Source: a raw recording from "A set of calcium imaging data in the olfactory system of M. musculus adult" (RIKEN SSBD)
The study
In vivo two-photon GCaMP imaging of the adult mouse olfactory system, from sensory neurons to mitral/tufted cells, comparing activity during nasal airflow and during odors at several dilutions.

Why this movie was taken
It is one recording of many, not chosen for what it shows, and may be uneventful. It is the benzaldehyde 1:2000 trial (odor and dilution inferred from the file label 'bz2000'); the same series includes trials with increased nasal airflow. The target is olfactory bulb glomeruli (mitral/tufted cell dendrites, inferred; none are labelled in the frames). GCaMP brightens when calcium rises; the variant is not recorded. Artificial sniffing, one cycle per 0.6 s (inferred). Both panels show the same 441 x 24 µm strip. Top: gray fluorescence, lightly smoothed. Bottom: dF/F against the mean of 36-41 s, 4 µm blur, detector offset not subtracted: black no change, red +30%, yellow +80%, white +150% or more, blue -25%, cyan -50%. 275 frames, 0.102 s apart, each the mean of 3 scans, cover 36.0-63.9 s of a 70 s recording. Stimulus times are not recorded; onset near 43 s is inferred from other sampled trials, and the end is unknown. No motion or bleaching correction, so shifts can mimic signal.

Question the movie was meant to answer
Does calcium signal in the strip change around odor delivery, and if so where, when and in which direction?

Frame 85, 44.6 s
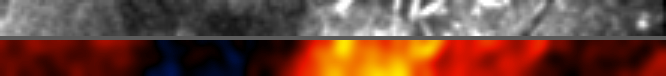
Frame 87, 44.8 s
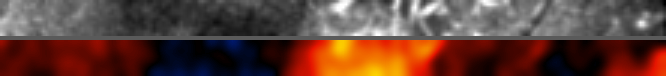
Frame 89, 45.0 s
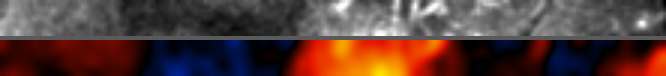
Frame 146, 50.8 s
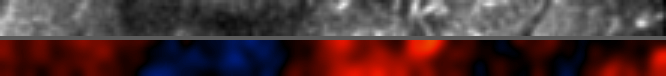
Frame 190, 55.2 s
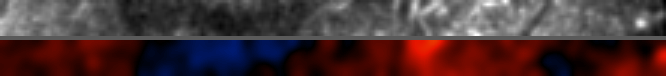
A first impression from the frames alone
A probable glomerulus driven by airflow is suppressed during odor, then rises for seconds to a pulsing plateau above its pre-odor level. Seen: before odor the dim stretch pulses with each inferred sniff, peaking at 8-9%. From about 44.8 s it sits 5-7% low and its pulse is less than half its earlier size. After the excited neuropil collapses at 55.6 s, its peaks grow from about 2% at 56.2 s to about 20% by 59.7 s, and it is still raised at 63.9 s with sharp edges on both sides. Both the mean and the sniff-locked gain reverse sign, which suggests a change in input gain rather than simple release. Inference: recovery of adapted or antagonized sensory axons, loss of presynaptic inhibition, or rebound of tufts. Known: mitral/tufted suppression elsewhere came mostly with reduced glutamate input [PMC8059884]. Slow focal change is not excluded, because fluorescence is low here and the border with the strongest responder is harder to see after odor.

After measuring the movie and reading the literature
Odor-silenced glomerulus overshoots after the odor
In one recording, one patch of a mouse olfactory bulb that pulses with each artificial sniff dimmed during benzaldehyde and, around the inferred end of the odor, climbed over about four seconds to well above its starting brightness; in one airflow-only recording it did the reverse.

Untested first: there is one odor trial, no blank or repeat, no stimulus trace, no axon or glutamate signal and no reference channel. Cause and mechanism are therefore open, and the claim covers one glomerulus-like stretch.

The dim stretch has sharp borders, three sub-regions that change together, and a pulse at the artificial-sniff period. In the single airflow trial, 14 of 14 sniff cycles during the stimulus lie above the pre-stimulus range and 7 of 7 late cycles below it. In the single benzaldehyde trial the counts reverse: 14 of 14 below during, 7 of 7 above late. The mean goes from 36.3 to 28.7 to 53.2.

The first reader's account needs one correction. The mean reverses sign, but the pulse, reduced to 0.39 during odor, returns only to 1.21 (interval 1.06-1.38) and is back to its original size in the last 2.5 s. That leaves the proposed change in input gain unproven. Nor does it prove a purely tonic change: in the airflow trial, pulse size at similar mean elevation overlaps the values after odor.

The best reading is suppression by odor followed by rebound or OFF excitation. Three results limit it. Recovery starts at about 54.9 s, just before the other responders collapse. The far-right region has a bump at the same moment, suggesting a shared fluctuation. And aftereffects are not generally inverted in the odor trial: of 22 blocks raised during odor, 4 stayed low late while 9 were raised. The strong neighbour cannot be the sole cause by ceasing to inhibit this glomerulus, because it undershoots equally after airflow, when the dim glomerulus goes down. Sensory-axon inhibition with recovery remains possible.

Processing is unlikely to produce the result. Averaging three scans (0.1 s) cannot create a change lasting seconds, and both panels agree on pulse ratios, although they share the same raw data. The movie is an excerpt ending at 63.9 s of 70 s, so the end of the plateau is unseen, and the unknown offset makes percentages uncertain. A single plane cannot exclude slow focus change; stable registration and opposite changes across the right border make it unlikely.

A 2026 study of mouse mitral/tufted glomeruli already reports anticorrelated post-odor activity and names rebound excitation after suppression. The probable source paper could not be read. What is left as new is one glomerulus with opposite sequences for air and odor, each seen once. Repeats, dilutions and blanks of the same strip would decide it.

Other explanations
1. Sensory axons inhibited by benzaldehyde, then excited during washout or recovery (about 20%). For: mean and pulse both shrink during odor; the rise is slow and starts before the inferred end, as a falling concentration could cause. Against: late pulse is near its original size, though this is weak because the airflow trial overlaps. No axon imaging.

2. Sole disinhibition by the strong neighbour's undershoot (under 10%). For: adjacent, opposite sign. Against: that neighbour undershoots equally after airflow (-29%) while dim goes down, and dim recovery starts before the neighbour falls.

3. Change in airflow or sniff drive (under 10%). For: the right-hand glomerulus also recovers over 56-60 s, so part of the climb may be shared. Dim and far right both bump at about 54.9 s, as they did at 41.1 s. Against: the right-hand glomerulus stops near baseline.

4. Spontaneous or state fluctuation (about 7%). For: single trial; left-end and thin-dendrite rises occur around 58-61 s. Against: 7 of 7 late cycles lie outside the pre range.

5. Focus drift or motion (about 3%). Against: stable registration and left-end pattern correlation 0.983 after odor, opposite changes across the right border. The image match falls during odor (0.788 in the right region, 0.904 in dim), which real activity could cause. No reference channel.

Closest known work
Nearest: PMC13066794 (opened in part), mouse mitral/tufted glomerular GCaMP6f with 5 s odors, and locust projection neurons. Same: suppressed glomeruli become active after odor, responders are suppressed, patterns last seconds; it names 'rebound excitation of glomeruli after suppression during odor presentations' and favours release of inhibition. Differs: mouse odors named in the passages read are acetophenone, methyl salicylate, eugenol and allyl sulfide (benzaldehyde appears there for locust); no airflow-only trial and no separate sniff-pulse measure in those passages. Left as new: one glomerulus followed through both an odor trial and an airflow trial, with opposite sequences.

PMC8059884 (passages): mitral/tufted suppression nearly always with reduced glutamate signal; no post-odor overshoot in the passages read.

PMC8578712 (passages): suppression persists under GABA-B block and is lost with APV+NBQX; no rebound in the passages read.

PMC3578271 (passages): transient OFF and inhibited responses in juxtaglomerular cells.

PMC13116878 (passages): airflow contributes to basal glomerular activity, allowing graded decreases.

PMC7335155 (passages): sensory-neuron antagonism and inhibitory responses; no post-odor overshoot in the passages read.

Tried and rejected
- Motion, saturation, repeated frames, clipping: none accounts for it.
- Bleed-through: the strong neighbour moves oppositely; mixed edges were left out.
- Generic post-stimulus rise: rejected by the airflow trial.
- Sole cause being the neighbour's undershoot: rejected by the same trial.
- Strong gain overshoot: rejected; ratio 1.21, then baseline size.
- My earlier wider rule, 'excited regions undershoot, suppressed ones overshoot': withdrawn. In the odor trial 4 of 22 raised blocks stayed low late; in the airflow trial 23 of 27 did.
- My earlier claim that mean and pulse come apart: weakened, because the airflow trial at similar mean overlaps in pulse size.
- Indicator ceiling as the reason for the small pulse: unlikely; airflow reached 174% with a pulse of 44.
- Absolute pulse phase across movies: abandoned, sniff phase being arbitrary.
- Eight PMC searches returned neither Iwata 2017 nor Inagaki 2020; a further search was refused (limit reached).

